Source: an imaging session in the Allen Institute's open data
# Layer 6 feedback cells divide up the moving scene, and twenty of them prefer motion against the flow

Show a mouse a small patch of moving dots, and one set of cells in layer 6 of its visual cortex becomes strongly active. Fill the rest of the screen with dots, and those cells fall almost silent while their neighbours take over. Average activity hardly changes, but different cells now carry it.

Among the cells that need a full screen, this recording held a surprise. About twenty responded best when the patch moved against its background, and they agreed on the directions: background sliding backward, patch moving forward. A running mouse would see something like this if another animal overtook it. All of this comes from one session in one mouse.

## The cells and the experiment

The neurons are those labelled in the Ntsr1-Cre mouse line, the corticothalamic cells of layer 6. Other work has shown that they send feedback to the visual thalamus and also recruit inhibitory neurons that turn down the cortical layers above (Olsen and colleagues, 2012; Bortone and colleagues, 2014). They fire sparsely, are sharply tuned, and receive a fifth or more of their inputs from higher visual and retrosplenial cortex (Vélez-Fort and colleagues, 2014). They are therefore well placed to adjust incoming signals according to context.

Here they carried the calcium indicator jGCaMP8s in a five-month-old female. A two-photon microscope followed 607 cell bodies, 14 times a second for 69 minutes, in a 400 µm square of primary visual cortex. They lay at depths of 404, 450 and 489 µm, which is shallow for layer 6, so their identity rests on the mouse line. The top plane held scattered cells and probably grazed the upper edge of the layer. Three more planes, 28 to 78 µm below the surface, caught fine labelled branches. Responses are given as the percentage rise in fluorescence (ΔF/F).

The mouse watched passively, head-fixed on a running disc. It saw small mapping gratings, full-screen drifting gratings, two minutes of grey and two of black. Then came 2,024 one-second presentations of bright moving dots on black. These showed a central patch alone, or the whole screen moving together, or the patch moving one way inside a surround moving another. On about half the trials, some or all of the dots moved at random. On the usual screen geometry the patch was about 25° wide. "Backward" here means from nose toward tail, assuming the institute's usual screen arrangement (Millman and colleagues, 2020).

The cells were far from unresponsive: 82% were tuned to gratings and 73% to the direction of whole-screen dots. Half had a clean excitatory receptive field, typically 22° across at half height, and these fields clustered on and around the patch.

## A surround changes which cells respond

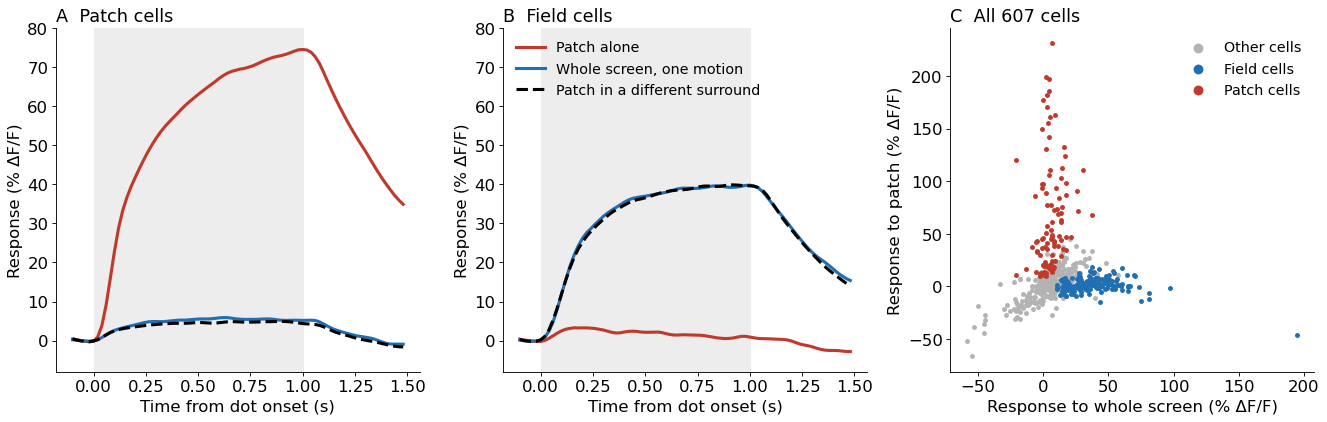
Ninety-seven cells (16%) clearly preferred the patch alone, and 162 (27%) clearly preferred the whole screen. I will call them patch cells and field cells. On trials not used to sort them, patch cells gave 67% to the patch and 5% to the whole screen (A). Field cells gave 38% to the whole screen and under 2% to the patch (B). The balance between the two groups told, without error, whether a surround had been present on each of 1,012 test trials. Yet mean activity across all cells was about 12% in both cases.

The strongest responders almost never served both stimuli (C). Seventy-eight cells exceeded 30% for the patch and 112 for the whole screen, but only four did both, where chance would give 14. Weak responders overlapped more, so these are the two arms of a continuous distribution.

The surround acted quickly. A tenth of a second after the dots appeared, patch cells had reached 23% without a surround and 3% with one. They showed no early burst that was later cut off. A surround moving opposite to the patch suppressed them as fully as one moving with it.

Receptive field position explains only part of this. Among cells centred more than 15° from the middle of the screen, field cells outnumbered patch cells three to one. But among those centred within 10°, 32 were patch cells and 29 were field cells. Glow from surrounding tissue does not explain the split. With that glow left in, every cell kept its preference, although the typical suppression of patch cells shrank from 91% to 72%.

Nor is this a simple preference for size. The central field cells that ignored the dot patch did respond to a small central grating on grey, at 24%. A screen full of bright dots also delivers much more light than a patch, and that brightening may help both to drive field cells and to silence patch cells. At constant brightness, patch cells still favoured small stimuli. Their early response to a full-screen grating was about a fifth of that to a small one, against nearly half in field cells. But gratings did not silence them: a full-screen grating in the best direction drove four in ten above 30%.

The probable mechanism for patch cells is fast suppression that pools all directions over a wide area. It could be inherited from the retina and thalamus or supplied by local inhibitory neurons. The two groups might also inhibit each other, but that is a guess.

## Gratings draw out an axis, dots a direction

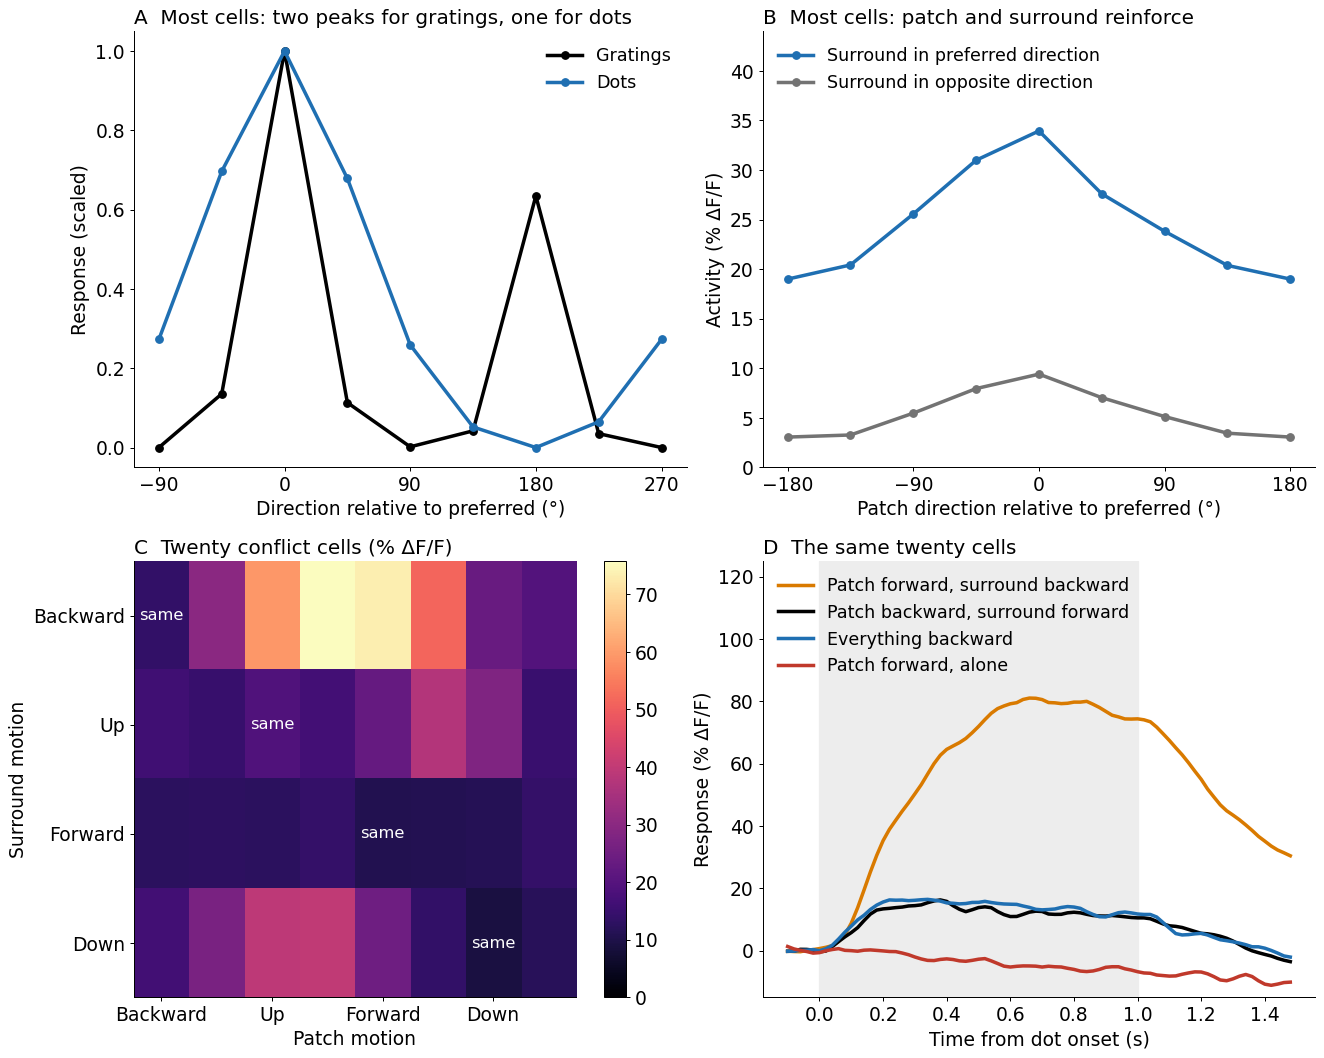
The same cell described motion differently depending on what was moving (A). Among 379 cells tuned to both stimuli, about nine in ten had two narrow, opposite peaks for gratings. The second peak averaged 63% of the first, and turning the grating by 45° removed nearly 90% of the tuned response. With dots, 94% of the cells had one broad peak. A 45° turn removed only about 30%, and the opposite direction was the worst of all.

Even among 78 strongly driven cells that responded almost equally to both directions of a grating, 94% had a single peak for dots. The two preferences were loosely related: the best dot direction lay a median of 26° from the grating axis, where chance is 45°. From the population, the direction of coherent whole-screen dots could be read correctly, out of eight, on 98% of held-out trials. When only 60% of the dots moved together, tuning kept 68% of its depth.

Gratings alone would thus have understated how much these cells know about direction. The broad peak is expected, because dots contain edges at every orientation and so stimulate an oriented receptive field over many directions of travel. The missing second peak is harder to explain. Dots may drive many oppositely tuned neurons at once, whose inhibition then cancels the weaker direction, although the two stimuli also differed in brightness and spatial scale.

## Most tuned cells blend the patch with its surround

Although the presence of a surround decided which cells responded, its direction usually worked together with that of the patch (B). A typical cell responded most when both moved its preferred way. Among cells tuned to direction in both regions, about three quarters preferred directions within 45° of each other, and 9% preferred roughly opposite ones.

The patch supplied a third of the direction signal overall, and only about half in cells centred within 5° of the middle of the screen. When patch and surround differed by 90°, the population signalled a compromise, 28° from the surround's direction toward the patch's. Some blending is expected, because most receptive fields straddled the edge of the patch.

Field cells were not blind to the patch. Their sensitivity to its direction was about three times greater with a surround present than without. This fits a cell that sums motion over a broad area and needs wide-field drive to lift it above threshold. Gaze shifts, which were not measured, could also have blurred the border between the regions.

## Twenty cells prefer one particular conflict

A small group broke the blending rule. Twenty-three cells (4%) responded clearly more to a conflict between patch and surround than to their best uniform motion or their best lone patch, in both halves of the trials. Shuffled trials typically produced about one such cell.

Four surround directions were tested equally often, so the preferences might have been spread among them. Instead, 20 of the 23 preferred the backward surround. Nineteen of those preferred the patch moving forward, or forward and upward (C). Among the remaining cells, only 29% had their best conflict response with a backward surround, close to an even share.

The twenty gave 73% to a forward patch on a backward surround (D). They gave 14% when everything moved backward, 11% when everything moved forward, and nothing to the forward patch alone. The mirror image, a backward patch on a forward surround, contains just as much conflict and gave only 12%. Vertical conflicts gave intermediate responses of 28% and 39%. One cell was almost pure, reaching about 150% for the preferred conflict and staying near zero for any uniform motion.

The response was dependable from its first appearance. The group's activity on each of the 44 fully coherent trials of its two best combinations exceeded that on all 396 whole-screen trials without a conflict. It fell to 42% when the dots were only 60% coherent. These were separate cells scattered across the imaged square, and 19 lay in the two deeper planes. Their uncorrected brightness distinguished the conflict from uniform backward motion, 26% against 9%, while the tissue around them barely did, 9% against 8%.

Standard tests would have made little of them. Their best grating response was a median of 10%, against 34% in other cells, and most lacked a clean receptive field.

Their modest response to any full screen of dots reached half its size in 0.11 s, and the extra response to conflict took 0.28 s. The direction signal of ordinary cells built up just as slowly, so the delay is no sign of a special late input. The twenty also fluctuated together from trial to trial, though not on a blank screen. Their correlation was 0.13, against 0.02 for ordinary pairs and about 0.08 for other similarly tuned pairs. A shared visual input would explain this, although different random dot patterns could also cause shared fluctuations.

Cells that favour opposing centre and surround motion are known in the mouse superior colliculus (Barchini and colleagues, 2018). Feedback from higher visual areas is another candidate source. My guess is that these cells flag objects moving against the backward flow that running produces. Only one patch position was tested, however, and the preferred pair of directions may differ elsewhere in the visual field.

## Some cells are most active when there is nothing to see

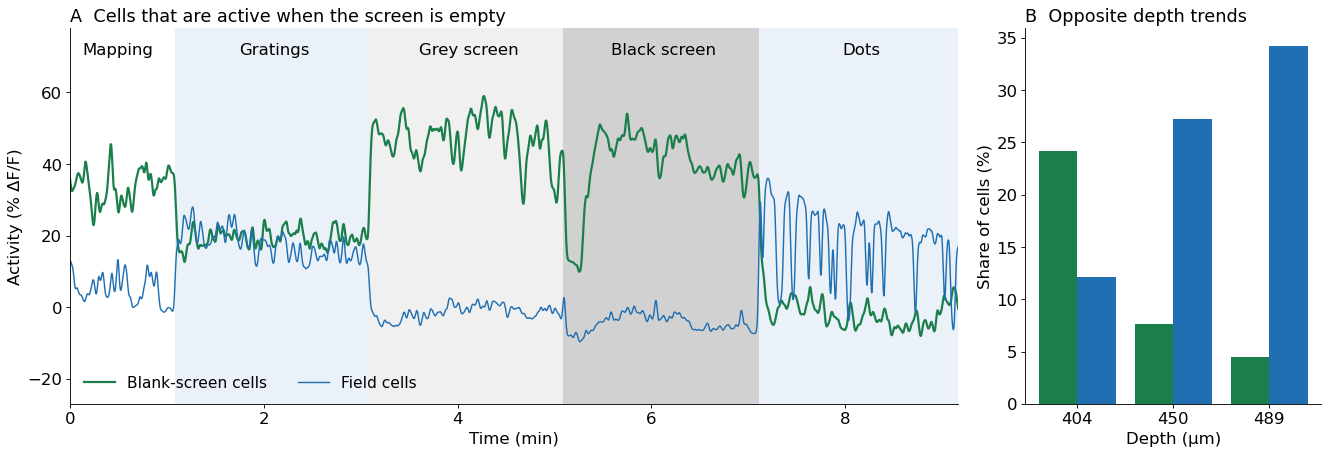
Sixty cells (10%) stayed active on the grey screen and shut down when the dots began (A, which shows their somewhat higher mean). Their median level was 38% on grey, 32% on black, 12% during gratings and about zero in the first two minutes of dots. Half of the drop occurred within about a second, and the surrounding tissue showed nothing comparable. They crept back to about 13% in the second half of the dots, through adaptation, a change of state or drift in the signal.

They also paused for roughly 12 seconds when the screen went from grey to black, and then most resumed. Small gratings flickering on grey left them fairly active, at 27% late in the mapping. It therefore seems to take a large change on the screen to quiet them, although each long blank came only once and arousal may have contributed.

These blank-screen cells were concentrated in the top plane (B). They made up 24% of cells at 404 µm, 8% at 450 µm and 5% at 489 µm. Field cells ran the other way, at 12%, 27% and 34%, while patch cells stayed between 15% and 18%. The trends held among cells that stood out equally well from their background, except that the faintest cells included few blank-screen cells at any depth.

Brightness mattered to some. About a third of the group lost more than half their activity on black, and one averaged 79% on grey and was silent on black. A cell outside the group did the reverse, averaging 229% through the two minutes of black and no more than about 10% in every other part of the session.

Visually activated and visually suppressed corticothalamic cells have been described before (Augustinaite and Kuhn, 2020). Steady excitation, overridden by visually driven inhibition, would produce the pattern seen here. It suggests that the thalamus keeps receiving feedback when the scene is empty, from a largely different set of cells.

## Some cells appear to reach the surface

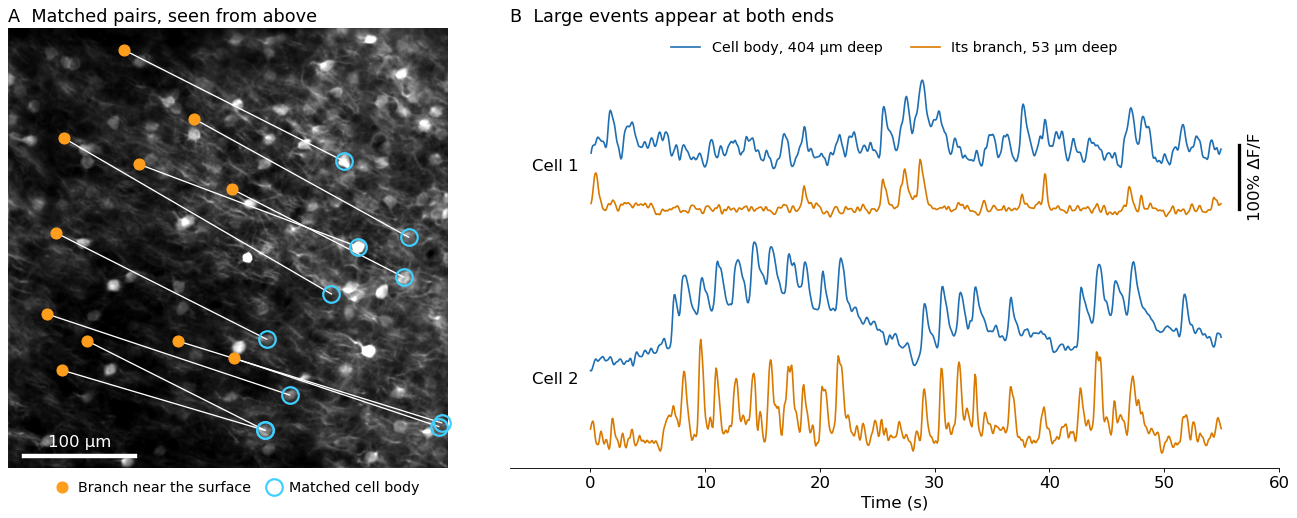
Corticothalamic dendrites usually end around layer 4, but some cells in this mouse line are known to reach layer 1 (Olsen and colleagues, 2012). Here labelled branches filled the planes just under the surface. Of 127 sampled segments, eleven shared their rapid fluctuations especially closely with one particular deep cell, ten cells in all.

These pairs were matched by activity alone, but their geometry agreed (A). Every branch was displaced from its partner in the same direction, by about 210 µm. An arbitrary partner would fall that close to the common displacement only one time in ten. The slant matches that of the dendrites visible among the cell bodies, and suggests that the cortical columns ran about 30° off the microscope's axis. Light leaking between planes would instead have linked points directly above one another. The branches are thus probably the cells' own apical dendrites, although they were not traced.

Seven of the ten partners lay in the top plane, which held only a fifth of the cells. The clearer signals there may have made matches easier to find.

In the three clearest pairs, 86–100% of branch events coincided with a rise in the cell body, against 11–15% by chance. The reverse depended on size (B). Of the largest third of cell-body events, 77–91% appeared in the branch, but only 9–49% of the smallest third did. Probably bursts of spikes travel up the dendrite while weaker firing fades or escapes detection. The imaging was too slow to show which end led. Such cells could sample layer 1, where much long-range feedback arrives. One further surface branch had the same preference as the conflict cells.

## Neighbours share a place in the world but little else

Receptive fields shifted in an orderly way across the tissue, by about 8° of horizontal visual angle per 100 µm. Function showed no such map. Patch cells and field cells were intermingled. Similarity of direction tuning was near zero except between cells within about 15 µm, whose light can mix. Shared trial-to-trial fluctuation fell only from 0.027 at 30–60 µm to 0.021 beyond 250 µm.

Activity on a blank screen did not reveal the groups. During dots, a pair of patch cells fluctuated together more than a patch cell and a field cell did, 0.048 against 0.011. With no stimulus, the figures were 0.036 and 0.029. How alike two cells were in their dot responses said essentially nothing about their coupling on a blank screen. This fits groups defined by the visual inputs they receive. Both groups were fairly quiet during those four minutes, however, so mutual excitation could have gone unseen.

## What remains open

Running, pupil size and gaze were not available. About 37 minutes into the session, mean activity stepped up from 10% to 14%, plausibly a change in arousal. The division of labour survived it. Patch cells responded at 68% before and 66% after, field cells at 38% and 37%, and the conflict response was as strong on both sides. Slow changes of state cannot explain differences between randomly interleaved stimuli, but eye or body movements triggered by a particular stimulus remain possible.

In this mouse, layer 6 feedback looked less like one gain signal than like several partly overlapping channels: for a lone patch of dots, a filled scene, an empty scene and one kind of relative motion. Whether those channels reach different thalamic targets is unknown. The most direct next test would be to move the patch and record running, to see whether the conflict cells prefer motion against the animal's own flow.

